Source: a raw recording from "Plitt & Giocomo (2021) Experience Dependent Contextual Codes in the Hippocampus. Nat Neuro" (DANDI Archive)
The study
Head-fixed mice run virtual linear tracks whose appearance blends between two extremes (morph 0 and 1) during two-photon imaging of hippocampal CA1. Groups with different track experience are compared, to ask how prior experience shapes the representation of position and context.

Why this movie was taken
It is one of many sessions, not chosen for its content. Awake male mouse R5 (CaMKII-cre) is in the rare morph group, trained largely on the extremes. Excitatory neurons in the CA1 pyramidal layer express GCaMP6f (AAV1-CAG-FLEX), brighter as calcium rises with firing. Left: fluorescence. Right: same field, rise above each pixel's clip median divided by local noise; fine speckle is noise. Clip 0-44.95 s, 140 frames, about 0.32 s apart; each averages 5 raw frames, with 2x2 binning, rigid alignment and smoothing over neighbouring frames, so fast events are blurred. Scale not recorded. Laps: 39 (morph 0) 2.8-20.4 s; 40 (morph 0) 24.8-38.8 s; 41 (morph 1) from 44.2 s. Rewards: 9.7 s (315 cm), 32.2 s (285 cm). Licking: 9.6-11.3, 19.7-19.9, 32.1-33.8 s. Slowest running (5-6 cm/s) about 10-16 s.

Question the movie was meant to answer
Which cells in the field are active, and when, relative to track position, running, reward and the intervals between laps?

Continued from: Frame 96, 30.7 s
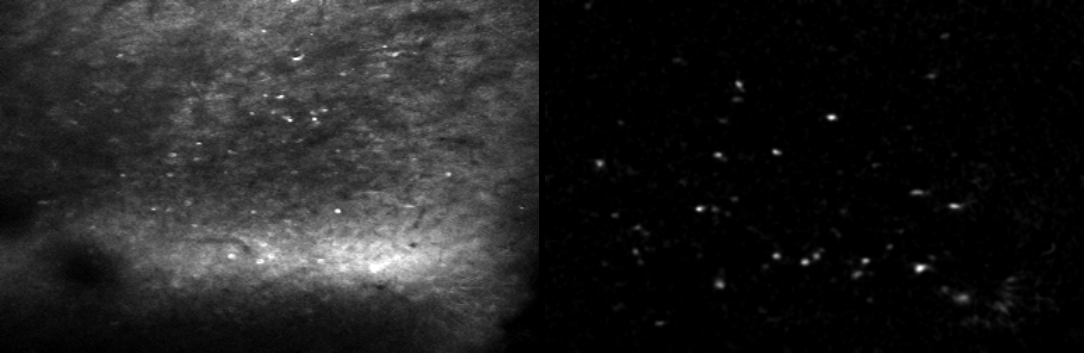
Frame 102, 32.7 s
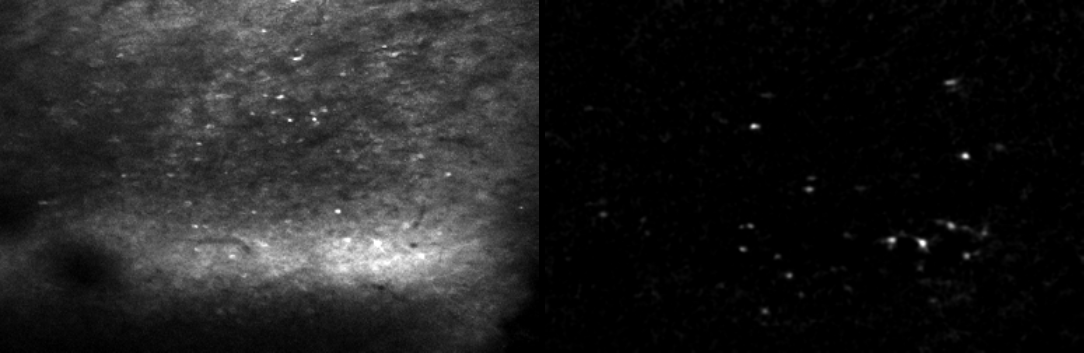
CA1 retires most of the pre-reward group, then recruits a compact set of band cells around licking (32.1 s) and reward (32.2 s). The upper- and mid-field somata and the elongated pair fade mostly by 31.4 s, although one upper-field soma peaks at 31.0 s and drops by 31.7 s. The strong band cell near the arbor declines more slowly. These unequal ends weaken the single-burst reading of the 30.7 s group and favour overlapping fields.

A soma above the band and a band-edge cell are clear by 32.0 s, the latter faint at 31.7 s, so approach or position may start them; smoothing could also shift onsets early. Two nearby band cells mostly strengthen after reward, with an arched process between them by 32.7 s as processes beside the edge cell also rise. This suggests bursts invading dendrites, though which soma owns the arch is unclear. Overall activity thins rather than surging, arguing against a broad reward burst. Almost none of the cells strong at lap 39's reward are active; the one shared cell peaked before reward here. The two rewards, 30 cm apart, thus recruit different sets.

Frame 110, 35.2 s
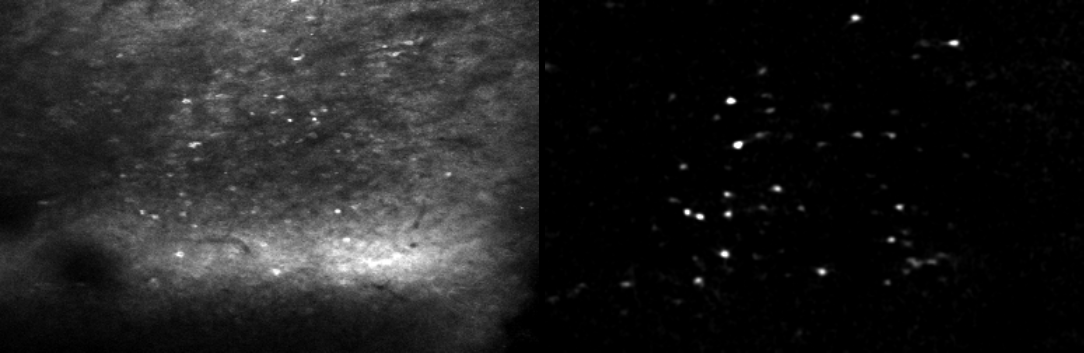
CA1 falls nearly quiet while the mouse licks, then re-engages many cells once licking ends (33.8 s), repeating lap 39's order. Most reward-time signals fade by 33.0-33.6 s, and the arched process is gone by 33.6 s. Of the two band cells it joined, one weakens while the other stays strong to 34.9 s, probably through repeated firing. Here the mouse also nearly stops, advancing only about 6 cm from 32 to 34 s, so consumption and lack of movement cannot be separated; on lap 39, cells returned while it was still slow.

The recovery is staggered at first. An elongated upper-field soma is faint at 33.6 s, strong by 34.0-34.3 s and weak by 34.9 s, and a nearby soma follows a step later. By 34.9 s many dispersed somata are active, including a close pair above the band and a cell whose process clears by 35.2 s.

That last cell was strong at lap 39's reward. Now it rises over two seconds after reward, with licking over, but the mouse is again at about 300-320 cm. A band cell seen at 12.0 s (322 cm) also returns near 310-320 cm. These cells follow place better than reward or licking, and favour a resumed relay, though a population event may contribute.

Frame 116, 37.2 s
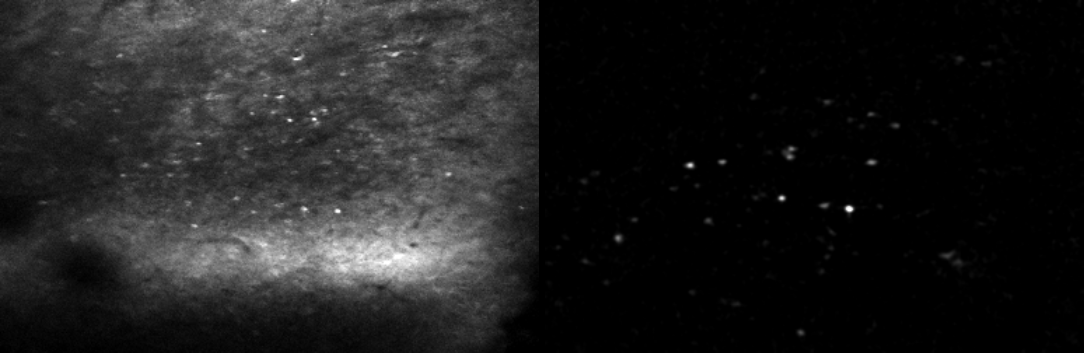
CA1 winds down the dispersed group that re-engaged after licking and passes activity to a much smaller set as lap 40 nears its end (38.8 s). The group ends unevenly: the close pair above the band is weak by 35.6 s and nearly gone by 35.9 s, while a strong band cell holds to 35.9 s and fades by 36.5 s. New cells rise meanwhile, so overlapping fields fit better than one population event, although unequal calcium loads could also spread the decays.

An elongated soma takes over from its strong neighbour, peaking around 35.9-36.2 s with its own short process. The process noted at 35.2 s may therefore have been partly this cell starting to fire.

After a weak spell at 36.5 s, the replacements are few and staggered. One mid-field soma peaks at 36.5-36.9 s, and a nearby cell follows by 37.2 s. Just above the band, an elongated cell peaks at 36.9 s as its neighbour strengthens further. Position or time could drive this sequence; reward and licking are long past.

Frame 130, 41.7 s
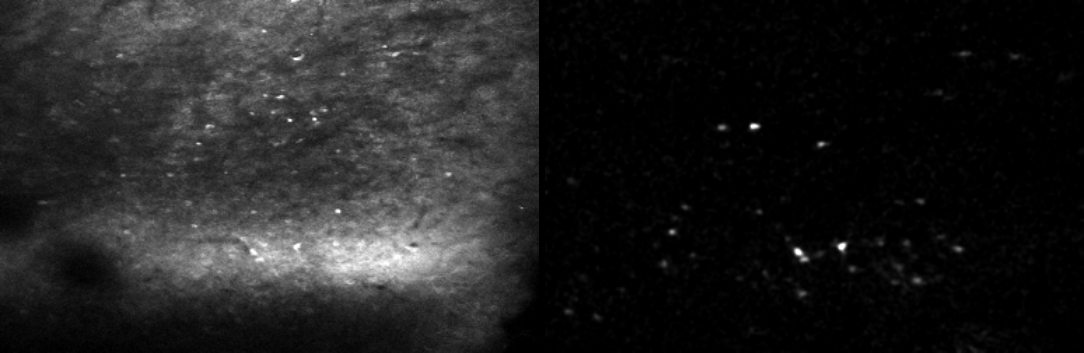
CA1 carries its relay across the end of lap 40 (38.8 s) and into the interval, ruling out the track's end as a general stop signal. The strong soma above the band holds to 37.8 s, when a lone soma below the band flares; both are gone by 38.8 s. By then at least three separate somata are strong, one with calcium in its processes. They stay raised at 39.5 s, so their activity spans the boundary. Two of them, including the one with processes, were also active around the end of lap 39 (20.0-20.7 and 20.4-22.6 s). They may mark the end of the track; in other virtual tracks, cells that kept a fixed track position were densest near the track's ends (PMC12229899).

Two local handoffs follow by 40.1 s: in each, a bright soma dims as its weak or silent close neighbour becomes strong. This favours individual drives over one shared burst. Most of the upper- and mid-field group fades by 41.1 s, while two touching bodies in the band become strong and persist to 41.7 s, joined by another band cell and two adjacent mid-field somata. Reward and licking are absent, so track end, elapsed time, running or internally generated activity are likelier drivers.

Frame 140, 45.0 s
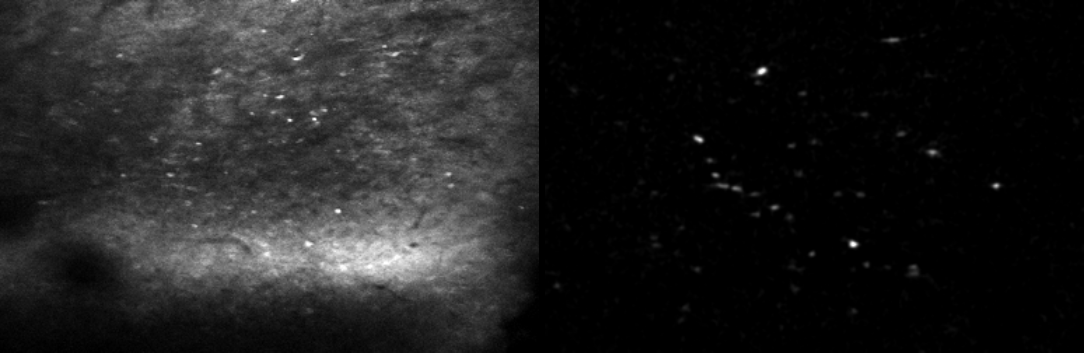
CA1 fills the rest of the interval with staggered firing, then switches sets as morph 1 lap 41 begins (44.2 s). The two adjacent mid-field somata fade by 42.4 s, when a nearby soma is strong; it stays high to 44.0 s, while a close neighbour joins from 43.3 s. In the band, the touching bodies yield to an adjoining soma that peaks near 42.7 s, then another by 44.0 s. These handoffs again favour individual drives.

A branching arbor beyond the band's far end lights up by 42.4 s and is nearly dark by 44.0 s. It lies lower than both lap 40 arbors and its branches match neither, so it is probably another neuron. Whole-arbor calcium events therefore occur between laps as well as on the track.

After a sparse 44.3 s, an upper-field soma, a mid-field soma and a band cell, all weak or faint then, are strong by 45.0 s, alongside a row of elongated signals. The upper-field soma also fired late in morph 0 lap 40 (about 36 s), so it is not exclusive to morph 1. The soma below the band that rose at the start of both morph 0 laps stays dark 0.8 s into this one. That could reflect context or lap-to-lap variability; one lap start cannot decide.

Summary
CA1 pyramidal cells represent the animal's situation through sparse, changing sets of active neurons, with GCaMP6f reporting their spike-driven calcium. Throughout the movie, activity passed among small, scattered groups of somata, most raised for about 0.5-2 s and some for longer, and neighbours often differed. This relay ran through the intervals (0-2.8, 20.4-24.8, 38.8-44.2 s) and across lap boundaries without a general stop, and the number of active cells did not follow running speed.

Several cells returned at similar track positions on the two morph 0 laps, including a large upper-field cell (3.9-6.1 and 27.5-29.4 s). The sets at the two rewards (9.7, 32.2 s) were almost entirely different. Activity thinned during licking (11.0-11.3, 33.0-33.6 s) and recovered after it (12.0, 34.3-34.9 s). A shared rise near 16.2 s re-used mostly cells active at 12.0-14.3 s, and another group rose and fell together at 22.6-23.9 s. Three different dendritic arbors beside the band filled with calcium, at about 24.9-26.8, 28.1-30.1 and 42.0-43.0 s.

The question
Largely answered for timing, partly for cause. Cells were active in every interval, around track starts (3.2, 25.2, 45.0 s), along both morph 0 laps, near rewards and after licking. With position interpolated from 2-s samples, the two laps' activity was more alike when aligned by position than by time from lap start or from reward, and more than at any time shift of lap 40. Examples are the large cell at about 40-150 cm; a soma below the band at the track start (2.9-3.9 and 24.9-27.8 s); and a mid-field cell at about 300-320 cm, at reward on lap 39 but over 2 s after reward on lap 40. Two somata were active around the end of both laps (about 20.4 and 39.1 s). These are candidate place cells; two laps cannot establish stable fields. No shared reward set appeared. Morph 1 contributes under a second, so context is open.

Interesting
1. Three arbors lit up one after another in the same corner, each with joint calcium entry along its branches, and their shapes do not match, so probably three neurons. In the two lap 40 events, branches faded before a rounded body at their base. This could be spike bursts invading dendrites or dendritic plateaus, which are proposed to drive new place fields (PMC12483510). The mechanism is unknown; faster imaging of dendrites and soma with intracellular recording could test it.

2. The soma that rose at the start of both morph 0 laps was still dark 0.8 s into morph 1 lap 41. It may be context-selective, or have failed on one lap. Confidence is low; comparing many starts of each morph would settle it. A soma active around both lap ends also fired early on lap 39 (4.9-5.5 s), so intervals can reuse track cells.

3. Quiet during licking occurred on both laps, but equally deep lulls came without licking (17.1, 22.0, 38.2, 44.3 s), and in another session from this mouse one of three licking bouts showed no thinning. On lap 39 cells returned while the mouse was still slow, so movement alone is not the switch. Comparing rewarded, omitted-reward and unrewarded stops at matched speed and position would separate these.

